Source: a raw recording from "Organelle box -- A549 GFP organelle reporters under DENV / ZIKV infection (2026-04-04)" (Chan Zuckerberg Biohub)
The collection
Live A549 human lung adenocarcinoma lines, each carrying one GFP-tagged organelle marker, were imaged in 3D every 6 h under uninfected, dengue virus and Zika virus conditions. The GOLGA2 line has two sets of these wells, with 18 fields per condition.

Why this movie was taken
It is one field of the dengue condition, well B5, in a survey of organelles during infection; it was not chosen for what it shows and may be uneventful. Left: GFP-tagged GOLGA2, a Golgi marker, as a maximum projection that may not span the cells' whole depth. Right: label-free phase, one plane, reconstructed from brightfield. There are 5 frames, at 0, 6, 12, 18 and 24 h after the first frame; filming began an unspecified few hours after virus was added, and the dose is not given. Scale 0.352 µm per pixel. Fluorescence is reduced in size, with fixed contrast and gamma 0.7; the brightest parts can saturate. Bleaching, drift and focus are uncorrected. No channel reports which cells are infected, and cells can move, divide or detach unseen between frames. Fields of one well may overlap and are not independent replicates.

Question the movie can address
Do the GOLGA2-GFP signal and the cells' appearance in phase change over 24 h in this dengue-exposed well, and how does this compare with the uninfected and Zika wells?

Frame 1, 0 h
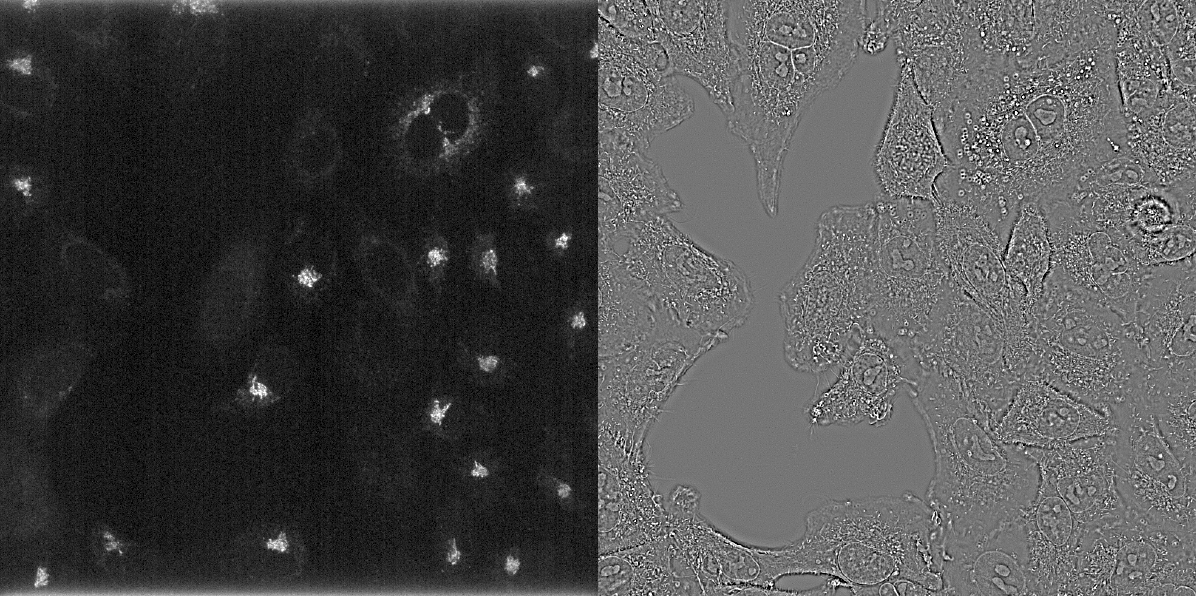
These A549 lung epithelial cells report on the Golgi through GOLGA2 (GM130), a matrix protein on its cis face that helps tether incoming ER-derived vesicles and link stacks into a ribbon. Microtubules and dynein normally hold that ribbon beside the centrosome. Dengue depends on this pathway: in other work it replicates on remodelled ER membranes, and its particles mature through the Golgi, where furin cleaves prM. The experiment asks whether infection disperses, compacts or dims this organelle.

At this first time point, already some hours after virus addition, most labelled cells keep an intact-looking Golgi: one compact, knotted cluster beside each nucleus, some with short tubular extensions. The clear exception is a large binucleate cell whose GOLGA2 spreads in patches around both nuclei, while phase shows its cytoplasm packed with round vesicles or droplets. Its size and two nuclei could account for that layout, so it is not evidence of infection. Several cells show only faint or diffuse signal, probably reflecting uneven tag expression, though Golgi outside the projected depth could also be missed.

The cells are mostly flat and spread, with nucleoli visible, around a cell-free gap. One rounded cell among them may be dividing or dying.

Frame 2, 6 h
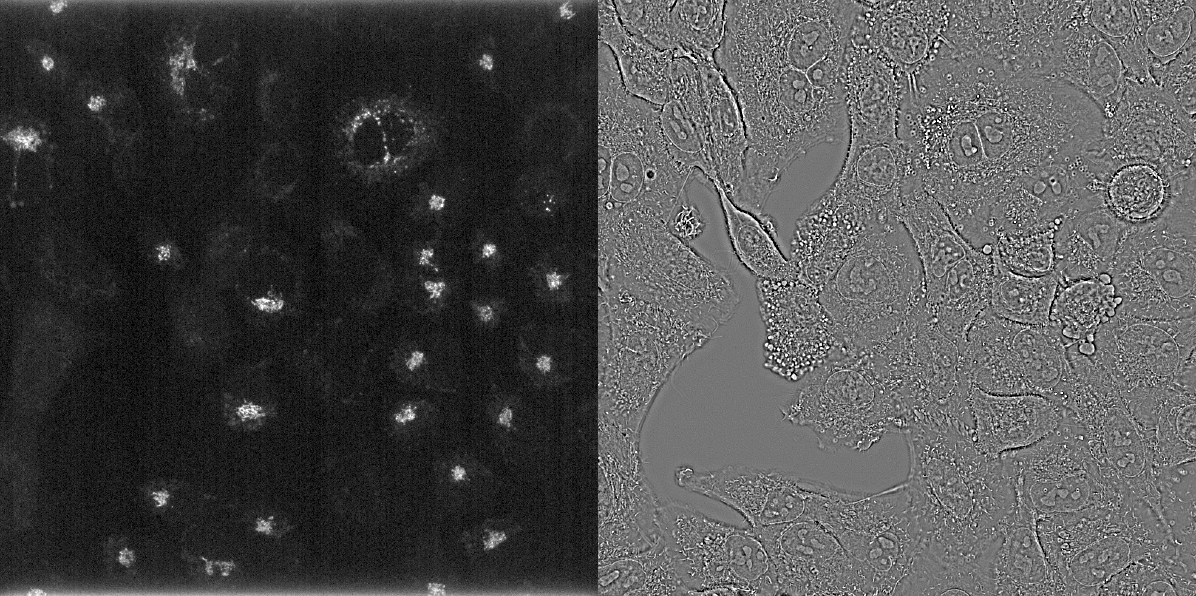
Over these six hours the A549 cells keep crawling and rearranging but mostly hold their Golgi together. Protrusions and a spindle-shaped cell now bridge part of the gap, and nearly every brightly labelled cell still gathers GOLGA2 into one juxtanuclear cluster, so there is no field-wide dispersal.

The exceptions are a few cells, including the largest. In the binucleate cell the patches look more beaded, and the puncta lying where its nuclei meet, partly present at 0 h, now form a full string. A trinucleate cell beside the gap spreads GOLGA2 as a loose network along its nuclei, and another cell extends two thin tubules from a bright core. Cells with extra nuclei often carry extra centrosomes, so several gathering sites could explain the first two; stress, infection or a focus shift could contribute.

A round cell about 20 µm across now contains only a few GOLGA2 puncta. Mitotic cells normally disassemble their Golgi, but dying cells also fragment it. The rounded body seen nearby at 0 h was only about 13 µm wide and held no clear GOLGA2, so it is probably not the same cell. Another nearby cell is blebbing, perhaps dying or dividing, yet its GOLGA2 remains clustered. Neither identifies dengue infection.

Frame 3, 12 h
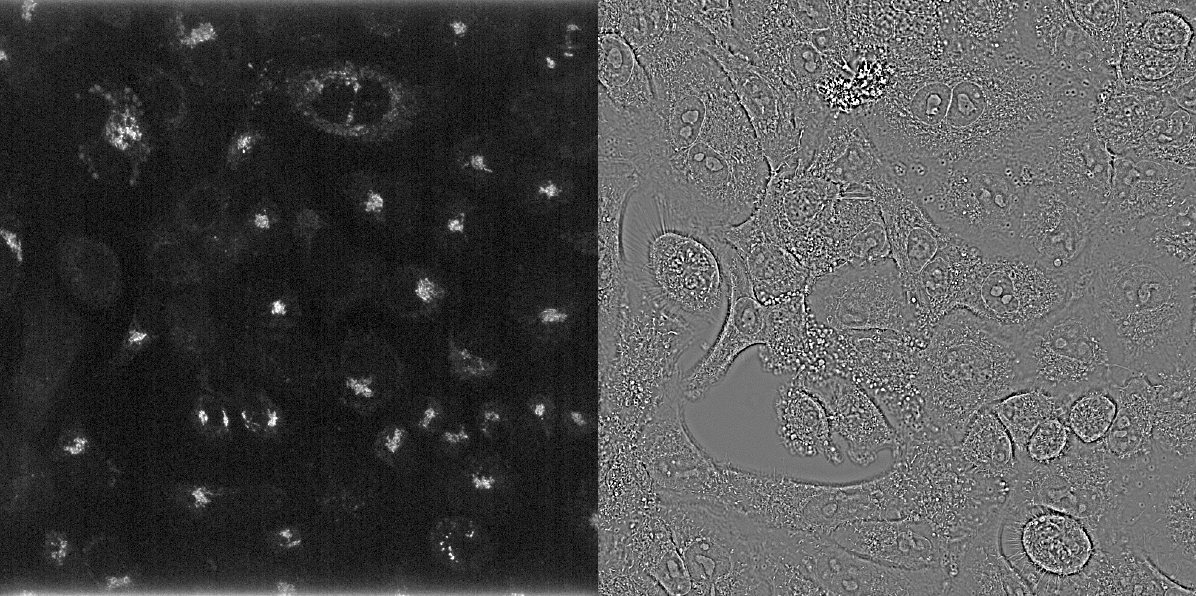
Division now explains the clearest Golgi changes in this field. A large rounded cell has broken its GOLGA2 into a few scattered puncta, as expected when mitotic kinases loosen Golgi tethering and stacks vesiculate. A second, ringed by retraction fibres, shows only diffuse signal; it is probably mitotic too, though weak tag expression could look similar. Beside the shrinking gap, two adjoining cells carry four small GOLGA2 clusters, apparently two apiece, which would fit daughters rebuilding the Golgi before its halves merge. Elsewhere three small, still rounded cells lie close together, each with its own small cluster, probably also recently divided.

The earlier round cell with puncta may therefore simply have been in mitosis; neither it nor the blebbing cell can be followed here. A dark granular clump probably marks a dead cell.

Most interphase cells keep compact ribbons, and their compactness is unchanged from 0 and 6 h. The binucleate cell's GOLGA2 is about a quarter dimmer and hazier around its nuclei, suggesting further dispersal, although focus or bleaching could contribute. Another large cell, apparently also with two nuclei, has scattered elements around a bright core. Widespread dengue-linked fragmentation is not evident.

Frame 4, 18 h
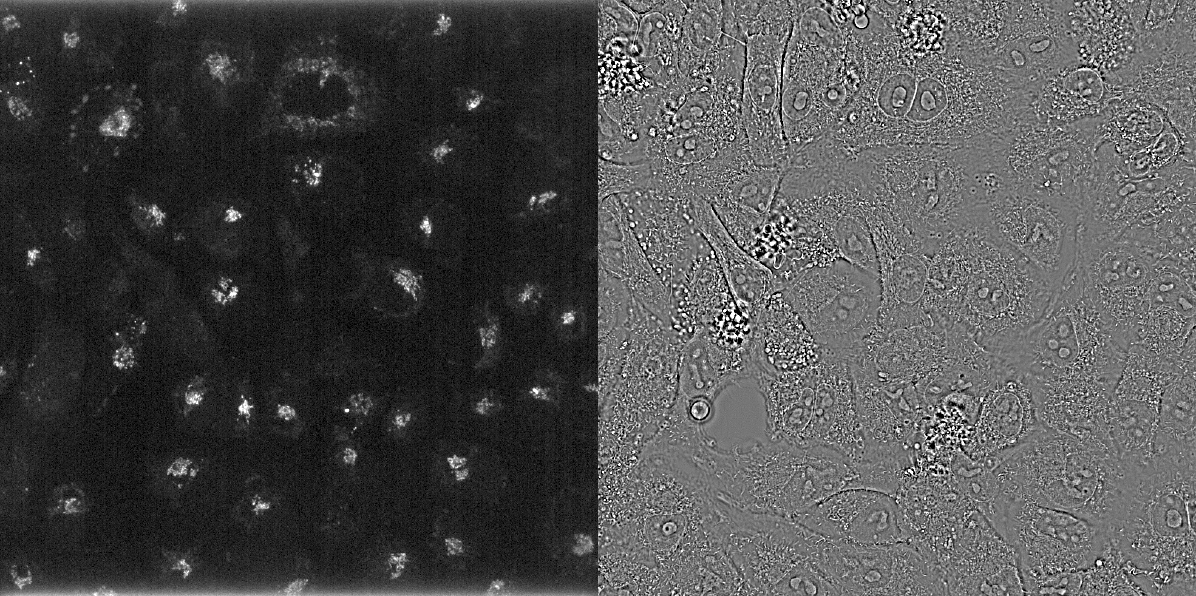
The Golgi of ordinary interphase cells begins to loosen here, while cell death has probably become more common. Most surviving A549 cells still keep GOLGA2 beside the nucleus, but more clusters are open, beaded or ring-like, and their median compactness falls below its level at 0 to 12 h. Two uninfected fields show no such fall by this time, so division and time in culture alone do not readily explain it; infection, stress or a local focus difference could.

Phase now shows about five dark granular clumps, against one clear example at 12 h; two uninfected fields show at most one granular patch each at this time. At least three lie near scattered or faint GOLGA2 puncta, suggesting cells whose Golgi matrix is breaking up as they die, possibly through caspase cleavage of golgins. Drifting debris over living cells is an alternative. Dengue can kill cells, but which cells are infected is unknown.

The large rounded cells have gone, consistent with completed division or detachment. Beside the nearly closed gap, single clusters have replaced the paired ones, supporting Golgi reassembly in daughters.

The binucleate cell keeps both nuclei and its dispersed Golgi, but has lost most of the string between them; the other large cell retains peripheral elements around its core.

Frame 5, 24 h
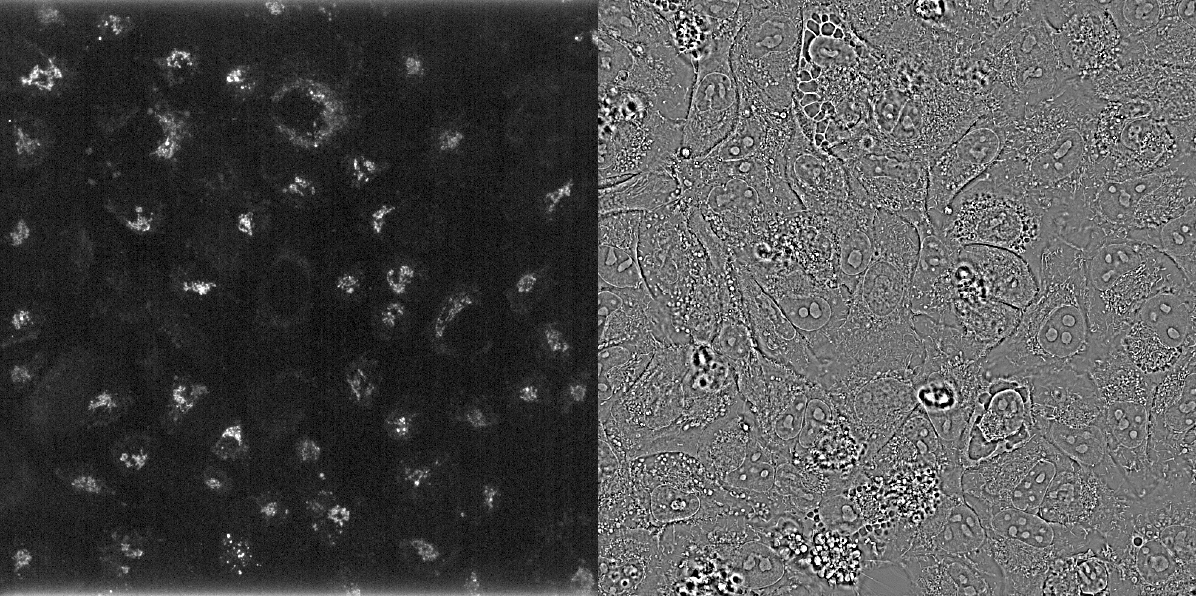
The A549 layer has now sealed its gap, but the damage seen in phase is growing and Golgi loosening has spread. Granular clumps number about a dozen and are bulkier, several of them gathered in one part of the layer. One overlies scattered GOLGA2 puncta, as expected if a dying cell's Golgi is breaking up, but another overlies a bright, gathered cluster, so it may be debris on a living cell. One cell is packed with large clear vacuoles, and smaller ones line the edge of a cell beside a clump. Dengue-related stress, swollen endosomes or ER could explain them, but infection status is unknown. Well away from the vacuolated cell, another cell has drawn in around its nucleus, leaving clear spaces at its edges, yet keeps a clustered Golgi.

Most cells retain juxtanuclear Golgi, but about a third of the clusters are now open, beaded or stretched around the nucleus, against about a tenth at 0 h. The other large cell's core has probably opened into an arc. The binucleate cell's GOLGA2 now forms a brighter perinuclear band, which weakens my 12 h suggestion of progressive dispersal.

This field shows loosening rather than widespread dispersal. Two uninfected fields show neither the loosening nor so many clumps, which fits an effect of infection but does not identify the infected cells.

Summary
These A549 cells hold the Golgi as a ribbon beside the nucleus: GOLGA2 helps tether vesicles and link stacks, while microtubules and dynein normally gather them. From 0 to 6 h most labelled cells kept one compact cluster as they moved around a cell-free gap; a few very large, multinucleate cells spread theirs. At 12 h a rounded, probably mitotic cell had scattered GOLGA2 into puncta, and adjoining cells held paired clusters, as expected of daughters rebuilding the Golgi. By 18 h single clusters had replaced the pairs.

The gap was nearly closed at 18 h and sealed at 24 h. Distinct labelled Golgi roughly doubled from 0 to 24 h, as in two uninfected fields, through division and probably cells moving in. Dark granular clumps, probably dying cells or their remains, rose from one at 12 h to about five at 18 h and a dozen at 24 h. From 18 h many surviving cells had looser, beaded or ring-like, but still juxtanuclear, Golgi. A binucleate cell kept dispersed Golgi throughout.

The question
Partly, and with a comparison of only a few fields. In this field Golgi clusters stay compact to 12 h, then open: the share with loose or broken outlines rises from about 9% at 0 h to 34% at 24 h. A second, less crowded field of the same dengue well changes alike (14 to 38%), which argues against crowding. Two uninfected fields from two wells barely change (10 to 11% and 15 to 17%). Two Zika fields from two wells loosen earlier, by 12 h, and further (to 47% and 62%). In other work both viruses give diffuse, dispersed GM130 in Vero and BHK-21 cells at 48 h [PMC8648732]; most cells here show a milder change.

Phase agrees: granular clumps accumulate in the dengue and Zika fields, most in this one, and are few in the uninfected fields. Brightness per Golgi falls in most fields, including one uninfected, so dimming is not informative. No channel identifies infected cells, the dengue fields compared come from one well, and focus may differ between wells; the link to infection is therefore likely, not shown.

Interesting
1. The binucleate cell kept both nuclei and a perinuclear Golgi, with puncta strung between the nuclei at 0, 6 and 12 h, mostly lost by 18 h. Extra centrosomes or nuclear-envelope microtubule nucleation could organise this. A giant cell in an uninfected field also scatters its Golgi, so infection need not be the cause. Pericentrin and tubulin staining, with microtubule washout, would test it.

2. Large clear vacuoles fill one cell at 24 h, and a gathered GOLGA2 cluster lies at its position. A cell in a Zika field has similar vacuoles at 24 h; none was seen in the two uninfected fields. Swollen endosomes or ER could produce them; in other work Zika causes paraptosis-like, ER-derived vacuolation [PMC6971992]. Their origin and link to dengue are unknown. ER and endosome markers plus viral NS3 or NS4B staining would help.

3. Some granular clumps lie over scattered puncta, others over gathered Golgi (18 and 24 h). These could be dying cells at different stages, or debris resting on or engulfed by living neighbours. Confidence is low. Minute-scale imaging with caspase-3/7 and membrane-integrity dyes, plus a pH-sensitive label on dying cells, would separate these.

